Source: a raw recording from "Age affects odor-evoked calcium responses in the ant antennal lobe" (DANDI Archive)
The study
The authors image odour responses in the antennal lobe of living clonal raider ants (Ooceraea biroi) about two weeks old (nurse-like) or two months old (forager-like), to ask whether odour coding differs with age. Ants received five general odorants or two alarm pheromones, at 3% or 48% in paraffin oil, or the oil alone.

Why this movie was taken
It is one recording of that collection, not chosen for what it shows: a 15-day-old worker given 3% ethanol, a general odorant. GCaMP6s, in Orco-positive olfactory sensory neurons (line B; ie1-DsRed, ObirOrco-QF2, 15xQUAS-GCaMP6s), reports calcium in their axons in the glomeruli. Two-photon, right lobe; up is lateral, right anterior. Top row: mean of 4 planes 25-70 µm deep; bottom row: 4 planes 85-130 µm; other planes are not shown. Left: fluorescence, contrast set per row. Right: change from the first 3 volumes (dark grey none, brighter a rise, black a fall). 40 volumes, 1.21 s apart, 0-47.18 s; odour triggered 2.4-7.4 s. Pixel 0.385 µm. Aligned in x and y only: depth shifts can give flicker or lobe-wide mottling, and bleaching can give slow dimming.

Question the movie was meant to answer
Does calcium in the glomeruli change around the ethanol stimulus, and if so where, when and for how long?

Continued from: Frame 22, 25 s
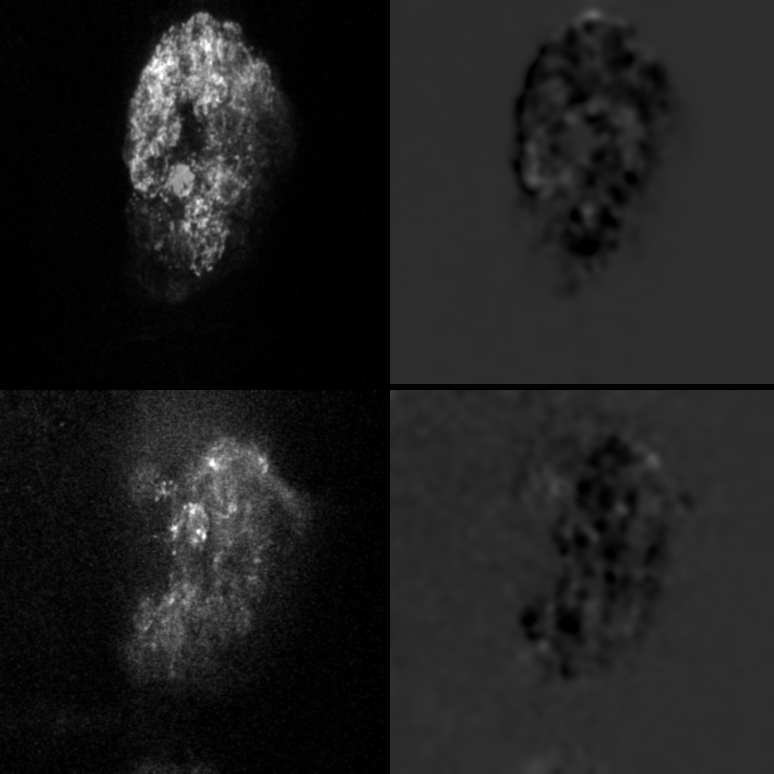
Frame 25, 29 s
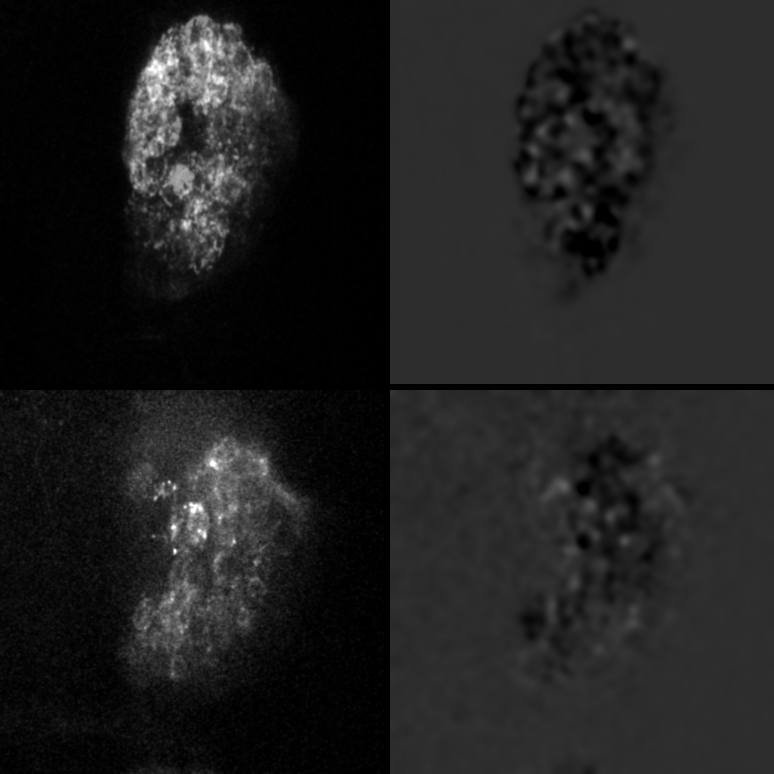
The sensory axons still show no glomerulus filling with calcium, about 22 s after the pulse, and the brain has probably kept shifting through several positions. At 27 s the deep posterolateral punctate cluster and the band beside the anterior strand brighten together; both fade at 28 s as the two compact medial dark patches return. The shallow lobe is also at its dimmest at 28 s, about 13% below baseline on average, and recovers only partly at 29 s, when much of the deep dimming lifts and curved glomerular outlines reappear toward the medial end. Inhibited terminals could recover, but that would not redraw their outlines, so altered sectioning is likelier.

The shallow medial terminals behave differently: they stay below baseline in every volume from 25 to 29 s, so the volume-by-volume alternation I described at 25 s did not continue and cannot by itself exclude sustained inhibition. Still, dimming there was present at trigger onset, and it now persists while the lateral rim fades and the posterior margin's dark line comes and goes. A changed tilt, perhaps with some bleaching, remains the simpler explanation.

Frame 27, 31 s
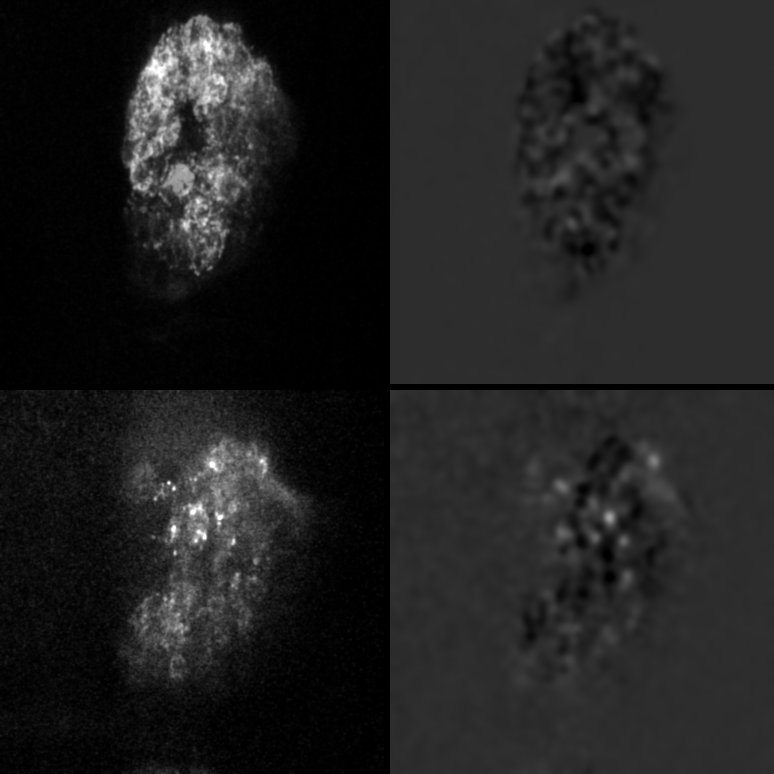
The sensory axons show no glomerulus-filling calcium rise about 23 s after the pulse, and the brain has probably settled at another depth or tilt. Shallow terminals recover over two volumes: the medial dimming that had lasted since 25 s shrinks to a small patch by 31 s, and mottling weakens across the lobe. Bleaching cannot reverse like this, so it contributed little to that dimming. Release from inhibition could, but the rounded outline of a glomerulus anterolateral to the unlabelled core also sharpens, favouring altered sectioning.

Deep axons brighten as several separate points. A central spot just anterior to the bright-rimmed glomerulus climbs from 29 to 31 s, as does one at the anterolateral edge beside the strand. This steady rise could be local late calcium. However, both spots are smaller than glomeruli, dark spots deepen near the central one, the bright glomerular rim breaks into puncta, and a small ring appears at the medial end. Bright axon clusters entering the sampled planes are likelier.

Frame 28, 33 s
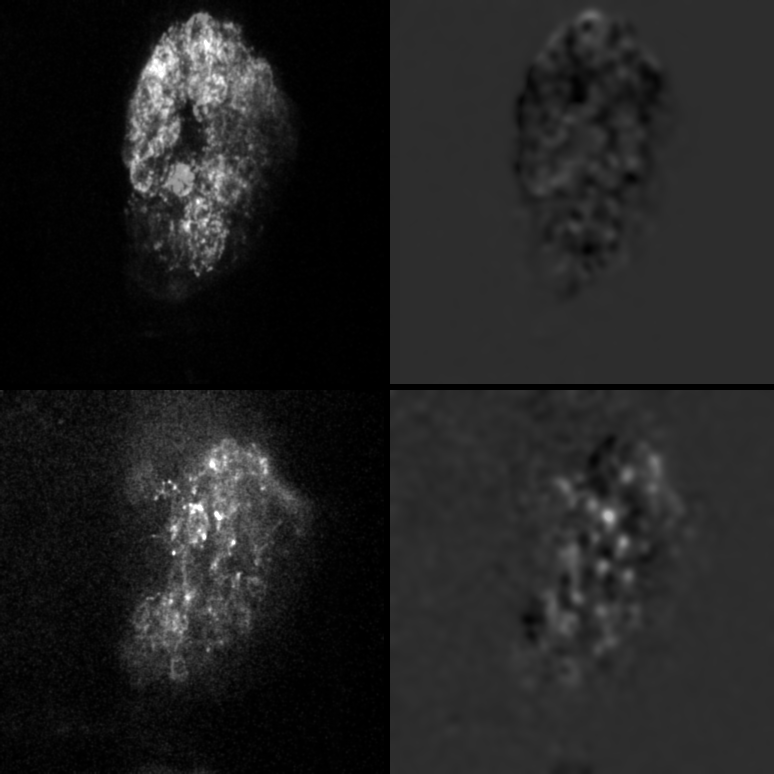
The sensory axons show no glomerulus filling with calcium about 25 s after the pulse. The brain has not settled as I suggested at 31 s, because both depth ranges change again. Deep axons brighten as scattered puncta and short streaks from the central region to the medial end, where much of the earlier dimming lifts. Their anatomy sharpens too: the bright-rimmed glomerulus regains a ringed outline, the small medial ring becomes clearer, and thin strands appear between. Widespread late firing could brighten axons but would not resolve these outlines, so better-placed sectioning is likelier.

The central spot is the best case for local calcium, having climbed since 29 s. It remains smaller than a glomerulus, and neighbouring puncta rise with it while the anterolateral spot weakens and spreads, so a bright axon cluster coming into the sampled planes still fits better.

In the shallow lobe, the lateral rim returns as the posterior margin darkens, the paired edge change expected from displacement or tilt.

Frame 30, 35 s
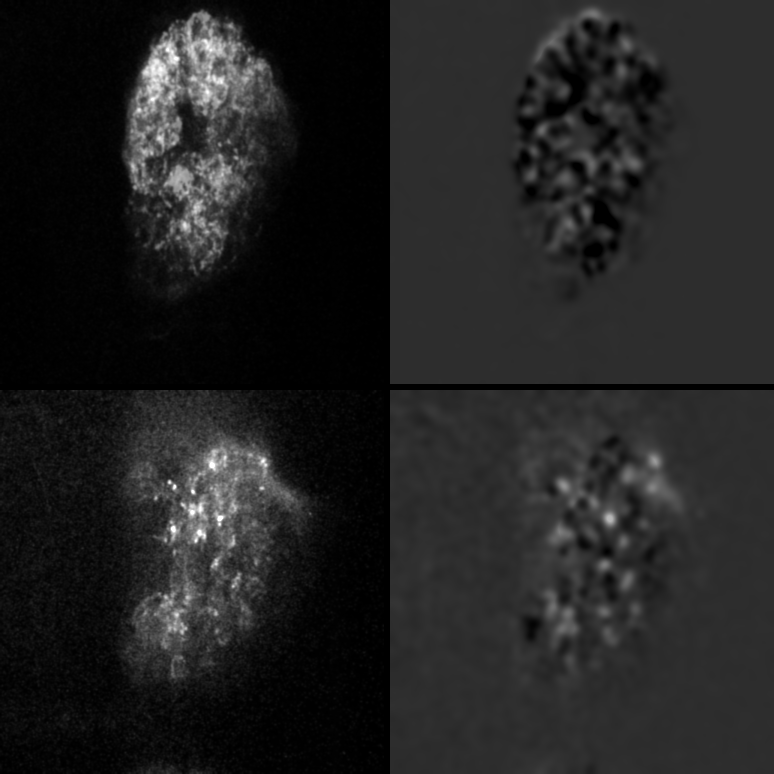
The sensory axons show no glomerulus filling with calcium about 28 s after the pulse, and the lobe has probably moved or deformed further; the shallow anatomy now differs from baseline more than at any earlier time. Over two volumes the shallow terminals break into a coarse mosaic of dimmed and brightened patches: dark patches deepen at the anterior side of the medial cluster and posterolateral to the unlabelled core, while the lateral rim's brightening extends along the posterolateral margin. Receptor-specific firing or inhibition should respect glomerular borders, but these patches are mostly smaller than glomeruli or cut across them. Anatomy changes too, as the bright plateau of the glomerulus medial to the core shrinks and the rounded outline posterior to it blurs.

Deep axons move in step. The bright-rimmed glomerulus breaks into puncta again and the small medial ring narrows, while the anterior strand and the anterolateral spot rebrighten. The central spot holds at roughly 70% above baseline, close to its 33 s level; slow local calcium there remains possible, though its surroundings are again sectioned differently.

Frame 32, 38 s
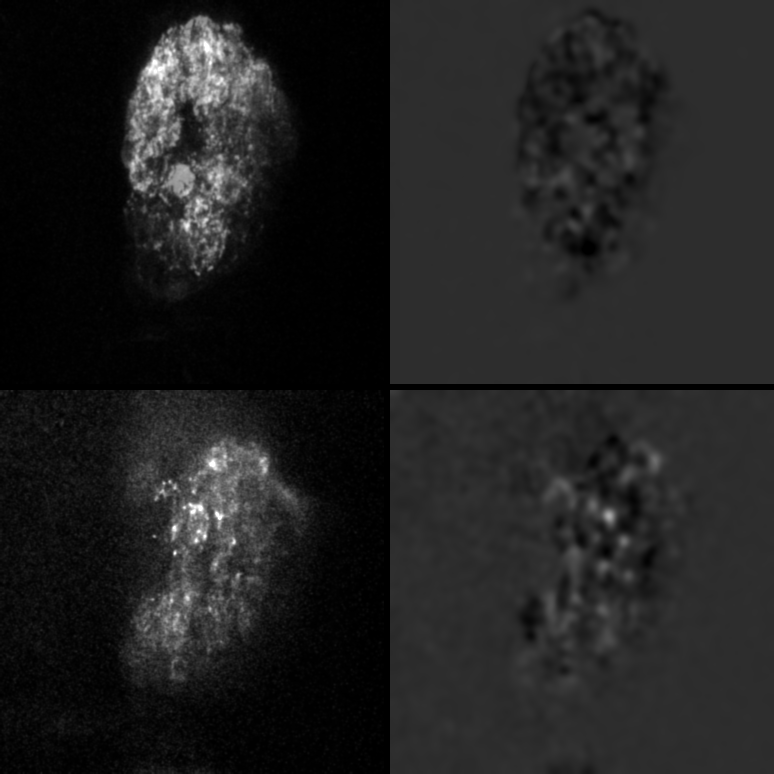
The sensory axons show no glomerulus filling with calcium about 30 s after the pulse, and the brain has probably moved back closer to its baseline position. Most of the shallow mosaic fades within one volume and weakens further by 38 s, along with the brightened lateral rim. The glomerulus just medial to the unlabelled core becomes rounded again, which marks recovered sectioning; its probably clipped plateau cannot report calcium. Only a compact medial patch stays clearly dim. Receptor classes released from inhibition together would not restore these outlines.

Deep axons also lose contrast: medial puncta soften into faint streaks, the anterior strand's rise fades, and the bright-rimmed glomerulus looks ringed again. The central spot weakens with them, from about 70% above baseline at 35 s to 56%, as partial return toward baseline depth would predict, but it stays the brightest deep change. Sustained local calcium or a lasting offset remains possible; its late onset and small size argue against an ethanol response.

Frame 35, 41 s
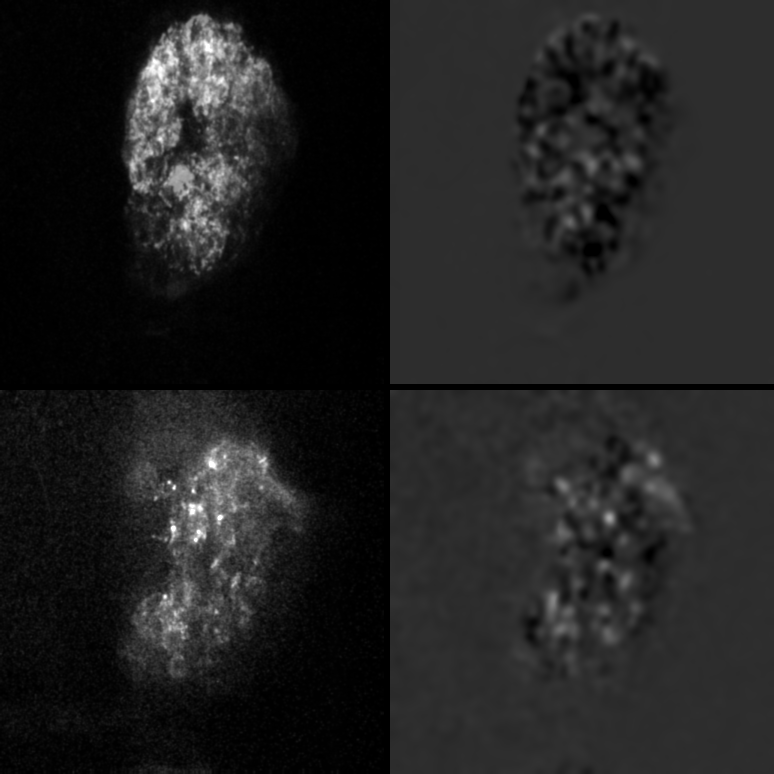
The sensory axons show no glomerulus filling with calcium about 34 s after the pulse, and the brain's return toward baseline was brief. Shallow terminals dim across most of the lobe at 39 s, most strongly at the medial end. By 41 s they form a coarse mosaic again, with brightened patches beside the dark ones and a faint lateral rim. The bright plateau of the glomerulus medial to the core turns smaller and ragged, as at 35 s, so the lobe has probably revisited a similar depth or tilt.

Deep axons fit this. The anterior strand brightens volume by volume into a broad wedge, the bright-rimmed glomerulus breaks into puncta, and rounded outlines sharpen near the medial end. The strand's steady rise could be calcium in an axon bundle, but it also rebrightened with the 35 s mosaic, so a bundle drifting into the planes is likelier. The central spot stays level at about 56% above baseline from 38 to 41 s while its surroundings change, so either local calcium or a lasting offset of a bright cluster is possible.

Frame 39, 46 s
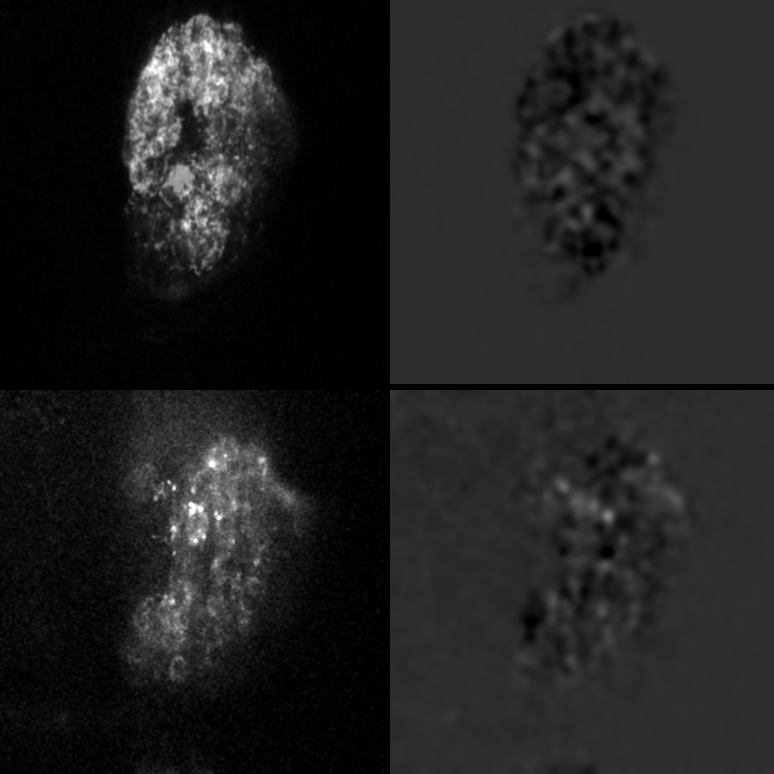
The sensory axons end this stretch, about 39 s after the pulse, with no glomerulus filled by a calcium rise. The brain has probably kept shifting by small amounts. The shallow mosaic softens by 44 s, partly returns at 45 s and weakens again, while the medial terminals stay dim throughout. That dimming could include bleaching or lower calcium, but it was already present at odour onset.

Deep axons split into fluctuating and lasting changes. The anterior strand narrows, broadens again at 45 s and then fades, which fits a bundle drifting through the planes better than steady calcium entry. Medial puncta fade as the small ring sharpens and the dark patch at the posteromedial edge deepens, again suggesting altered sectioning. The central spot persists, weakening from 56 to about 37% above baseline, so a lasting offset or local calcium remains possible.

In these planes, 3% ethanol therefore gives no convincing glomerular response. The brief, diffuse lateral rise during the pulse has not recurred; it, other weak activity within the motion noise, and activity in planes not shown remain possible.

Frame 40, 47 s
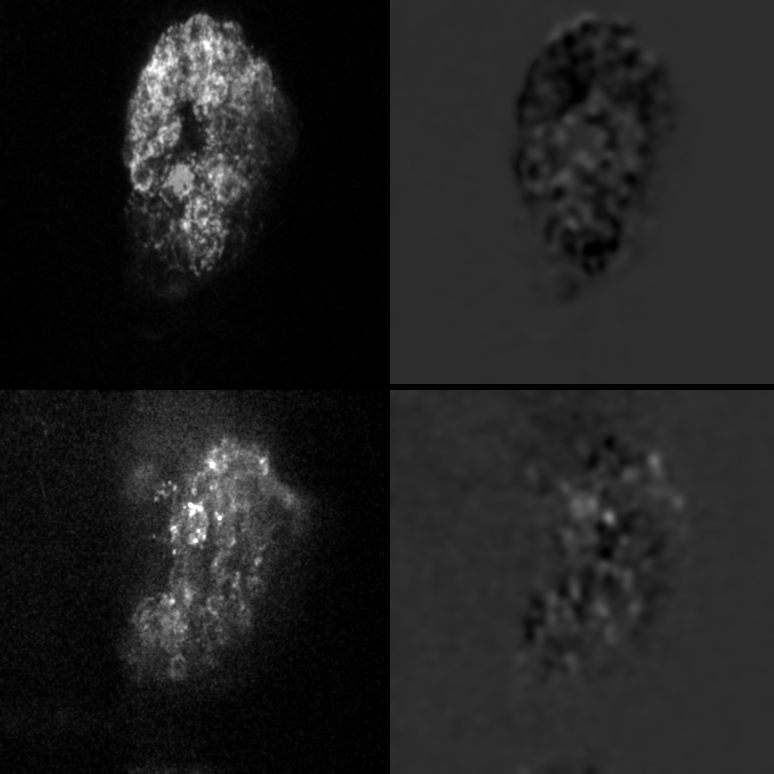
The sensory axons finish the recording, about 40 s after the pulse, with no glomerulus filled by a calcium rise; the last change again looks mechanical. Shallow terminals across the lateral half dim within one volume while a faint rim brightens at the lateral tip, much as at 21 s. Falling calcium in many receptor classes could darken that region, but a small ringed glomerulus also sharpens at the posterior margin, so displacement or tilt is likelier, and bleaching is too slow.

Deep axons are resampled too. The anterior strand breaks into weak spots as the anterolateral spot brightens, the puncta beside the central spot merge into a broader patch, and the posteromedial dark patch shrinks. The central spot persists at about 40% above baseline. In a second recording from this ant, a similarly bright axon cluster lies at the matching place before any odour, so an offset of a bright structure from its baseline position fits better than slow calcium.

The conclusion at 46 s stands: no convincing glomerular ethanol response in these planes.

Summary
Each Orco-positive sensory neuron sends its axon from the antenna to a glomerulus in the antennal lobe. In insects generally, neurons sharing a receptor converge, so an effective odour should raise calcium through whole glomeruli. GCaMP6s outlines these axon terminals at rest: packed, often ringed glomeruli in the shallow planes, and fewer glomeruli with strands in the deep planes. During the ethanol trigger (2.4-7.4 s) and for 40 s afterwards, no glomerulus filled with a sustained rise. Two small changes coincided with the odour: the lateral third of the shallow lobe brightened diffusely by 5-7% from 5 to 7 s, and a deep medial spot jumped to 40% above baseline at 5 s, then declined unevenly. Most later changes probably came from brain movement. Shallow medial terminals dimmed and recovered in alternate volumes from 21 to 25 s, then stayed dim to 29 s; the whole shallow lobe was dimmest at 28 s. Deep puncta brightened around 33 s, and coarse shallow mosaics appeared at 35 and 41 s. Glomerular outlines changed alongside, which altered sectioning explains better than firing. One deep central spot outlasted these swings, weakening through 47 s.

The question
This movie answers the question partly. It shows no convincing glomerular response to ethanol in these planes, so no responding glomerulus can be named. The best odour-timed change is the diffuse lateral rise, which begins between 4 and 5 s, is nearly gone at 8 s and never recurs. A second 3% ethanol recording from this ant has a similar rise at 5 s, but two other ants do not show it, and a valve-locked movement is not excluded. The deep medial spot could be a few responding axons, but it is smaller than a glomerulus and absent from the second recording. Frames at 10 to 18 s show no clear off-response. Medial dimming was already present at 2 s and came and went later, so it is poor evidence for inhibition. Given 3% 3-hexanone, this ant's deep terminals rose strongly from 5 s and faded over the next half minute, so its axons and indicator can respond; failed delivery in this trial remains possible. The second ethanol recording also has a local deep rise of about 60% beside the bright-rimmed glomerulus at 5 s, which this trial lacks. Ethanol may therefore act weakly or inconsistently here. Weak responses could hide in the motion noise, a clipped glomerulus or planes not shown.

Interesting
1. Several glomeruli have bright rims, so sensory terminals may occupy a shell around a sparsely innervated centre, as in most honeybee glomeruli (PMC3807565). I am moderately confident. The evenly filled glomerulus medial to the unlabelled core is not an exception that can be trusted, because its signal is probably clipped. High-resolution stacks at lower gain, with projection neurons co-labelled, would test it.

2. The deep central spot climbs from 29 s, peaks near 75% above baseline at 33-34 s and is still about 40% at 47 s. It could be spontaneous calcium in a few terminals, but a matching bright cluster is present before odour in the second recording, so a bright axon cluster offset in depth is likelier; confidence in activity is low. Repeated no-odour recordings with three-dimensional registration and a calcium-insensitive axonal marker would separate these.

3. The lobe seems to shift repeatedly, including the volume-by-volume alternation at 21-25 s. Haemolymph pumping or muscle contraction might drive it. I am fairly confident of movement, but not of its cause. Fast single-plane imaging alongside recordings of heartbeat and muscle activity would test this.

